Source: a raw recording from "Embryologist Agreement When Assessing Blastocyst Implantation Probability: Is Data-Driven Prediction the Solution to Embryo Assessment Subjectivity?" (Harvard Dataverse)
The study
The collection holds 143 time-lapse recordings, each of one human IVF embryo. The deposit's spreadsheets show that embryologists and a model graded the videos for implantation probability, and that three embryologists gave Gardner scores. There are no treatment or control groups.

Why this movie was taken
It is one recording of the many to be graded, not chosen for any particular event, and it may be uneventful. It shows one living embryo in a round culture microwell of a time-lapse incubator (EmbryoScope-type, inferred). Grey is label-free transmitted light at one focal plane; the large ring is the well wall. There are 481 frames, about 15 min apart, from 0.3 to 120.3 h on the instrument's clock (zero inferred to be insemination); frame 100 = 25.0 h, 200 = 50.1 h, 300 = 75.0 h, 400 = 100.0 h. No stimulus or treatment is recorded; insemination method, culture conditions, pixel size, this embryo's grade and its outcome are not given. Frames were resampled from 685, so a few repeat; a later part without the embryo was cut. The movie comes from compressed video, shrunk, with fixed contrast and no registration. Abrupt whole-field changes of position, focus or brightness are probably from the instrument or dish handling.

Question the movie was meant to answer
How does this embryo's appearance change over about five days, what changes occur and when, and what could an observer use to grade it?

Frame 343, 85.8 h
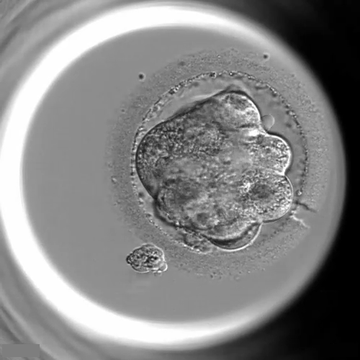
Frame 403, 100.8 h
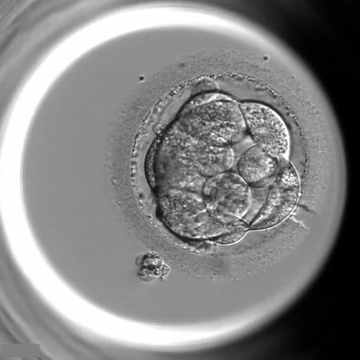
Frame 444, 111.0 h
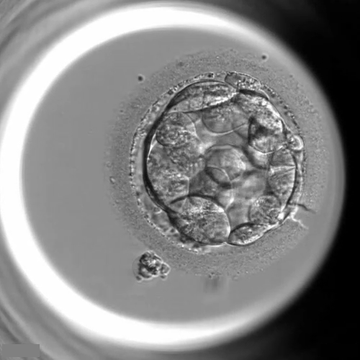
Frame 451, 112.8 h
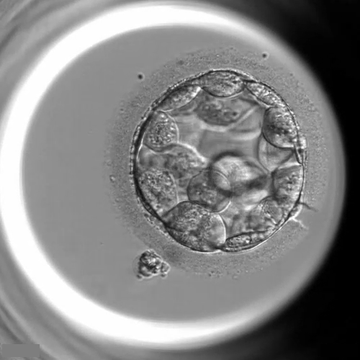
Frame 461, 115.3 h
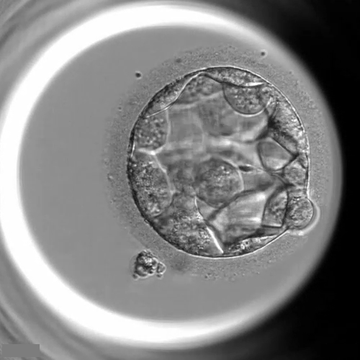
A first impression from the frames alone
Possible first fluid pocket at the breach-facing edge, hours before obvious cavitation. Seen: at 92.8 and 96.3 h a very bright, lens-like spot paired with a dark patch sits between outer cells beside the breach. By 99.5-100.8 h that same region holds dark or clear intercellular gaps, and a crescent outer cell covers a clear space. The notes date fluid spaces only to about 100.8 h. Known: blastocoels can begin as small intercellular lumens that later enlarge or merge. Inference: the spot may be the first pocket of trapped fluid, placing the start of cavitation up to 8 h earlier. Why it lies at the breach is open: less local confinement, cells at that edge sealing first, or coincidence. A curved cell edge acting as a lens is the main alternative.

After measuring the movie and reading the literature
Bright spot is probably glare, not early fluid
A bright spot in a four-day-old human embryo, thought to be its first pocket of fluid, did not grow, appeared outside the embryo's outline for three frames, and resembled a glow seen a day earlier, so it is more likely light bent where cells meet.

First, what could not be tested: the movie has one focal plane, no fluid dye and no matched embryos with and without a zona opening. So the nature of the spot is inferred, and the claim is about one spot in one embryo.

A human morula becomes a blastocyst when its outer cells seal and pump fluid inward; small spaces between cells join into a cavity (established; reviewed for mouse in PMC8445475). The first reader suggested that a bright spot beside the zona breach was the first such pocket, up to 8 h before obvious spaces.

The spot is real. It appears between 90.3 and 90.5 h, peaks at 224-241 grey levels on a background of 142 up to 97.3 h, and is weaker until 99.3 h. Drift is below 1 px.

It does not behave like a growing pocket. Its area stays at 30-60 px without a trend, then falls to 0 by 99.5 h. In 3 of 36 frames (96.8-97.3 h), when the covering cell draws back, the glow lies over the space outside the embryo outline; texture there is that of empty space in 2 of the 3. The link is not perfect: at 96.5 h the spot merges with the cell edge and then moves several pixels per frame, so this could be a new glow at the same notch. A day earlier, at 75.0-76.5 h, a glow as bright, with a dark smooth patch beside it, sits at a notch near the breach in 4 of 4 frames viewed, when no blastocoel is expected. That glow lasted about 2 h, against about 7 h here. I read the spot as light bent at a cell notch, about 75%.

Clear spaces do follow: a slit roughly 60 px away by 98.3-98.5 h, a lower-left gap by 99.3 h, and space under the crescent cell by 100 h. These first spaces are multiple, not confined to the breach, and largely lost near 104 h before returning by 106 h.

One part of the idea survives weakly. The dark patch beside the spot is dark and smooth in 32 of 38 frames, and clear space opens there at about 100 h. But it does not enlarge, and similar patches are common at cleavage stages. Shading direction did not settle it; the one blastocoel reference resembled the spot.

The three other movies show no such pocket in the frames sampled, but no zona opening was identified in them, so the breach is untested. The record does not mention cavitation onset and the paper was not found. The practical message is modest: one bright spot in one focal plane should not be used to date cavitation.

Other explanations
1) The dark patch, not the bright spot, is an early gap between cells that widens at 99.5-100.5 h: about 12%. For: same place, dark and smooth in 32 of 38 frames. Against: no growth over about 8 h (171 px at 90.5 h, 108-127 px at 98.0-98.3 h); similar patches lasting 27-58 frames are tracked at cleavage stages in at least 8 tracks of this movie.
2) A refractile fragment or droplet out of focus: about 8%. For: lens-like, can lie outside the outline. Against: no edge comes into focus.
3) The bright spot is trapped fluid: about 5%. For: frames 387-389 could be a different glow; the single blastocoel reference had a similar shading direction. Against: no growth, fades before space opens, control glow at 75 h.
4) The breach sets the site: untested. Early gaps are also at upper right and lower left; they are largely lost near frame 415 and return by frame 423.

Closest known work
Nearest opened: PMC8445475, a theory paper describing mouse blastocoel formation from many microlumens at cell contacts that coarsen into one. Same: several small spaces between cells before one cavity. Differs: modelled, micrometre-scale, no zona opening. PMC12652751 (opened): EmbryoScope study defining tSB as the start of a cavity forming; same event, no earlier bright spot in the passages read. PMC5383253 (opened): zona opening size and hatching shape in mouse, not where cavitation starts. PMC6912163 (not opened; abstract): fluid vesicles secreted between cells at lumen onset in mouse. PMC3606362 (not opened; abstract): laser openings in mouse morulae and hatching. Left as new: nothing established; only a caution about reading bright spots in one focal plane.

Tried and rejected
Shading direction: the spot pair points -31 to -57 degrees, three early gaps -122 to -165, but the one blastocoel reference points -24, close to the spot, and cells and polar body range from -82 to 176; no conclusion, and the blastocoel value goes against my reading. Texture as a mark of fluid: fails its control. Texture of the bright spot itself: 8.8-17.3 at detected candidate frames and 9.2-17.7 at earlier hits, so it does not separate them. Detector rate: candidate window 16 of 40 frames, highest in this movie, against 14 of 40 for frames 241-280 and 0-6 of 40 in other windows before cavitation; some window hits are other places. Raw-data handling: contrast stretch, video compression and shrinking to 360 px could exaggerate the brightness (0-12 of 81 pixels saturated in frames 383-399) and soften texture; frame resampling made two repeats. None would create a spot lasting 7 h. The single focal plane is the main way the raw data could produce a false pocket. Literature searches on zona opening and cavity site, and on early pocket signs, gave no match.

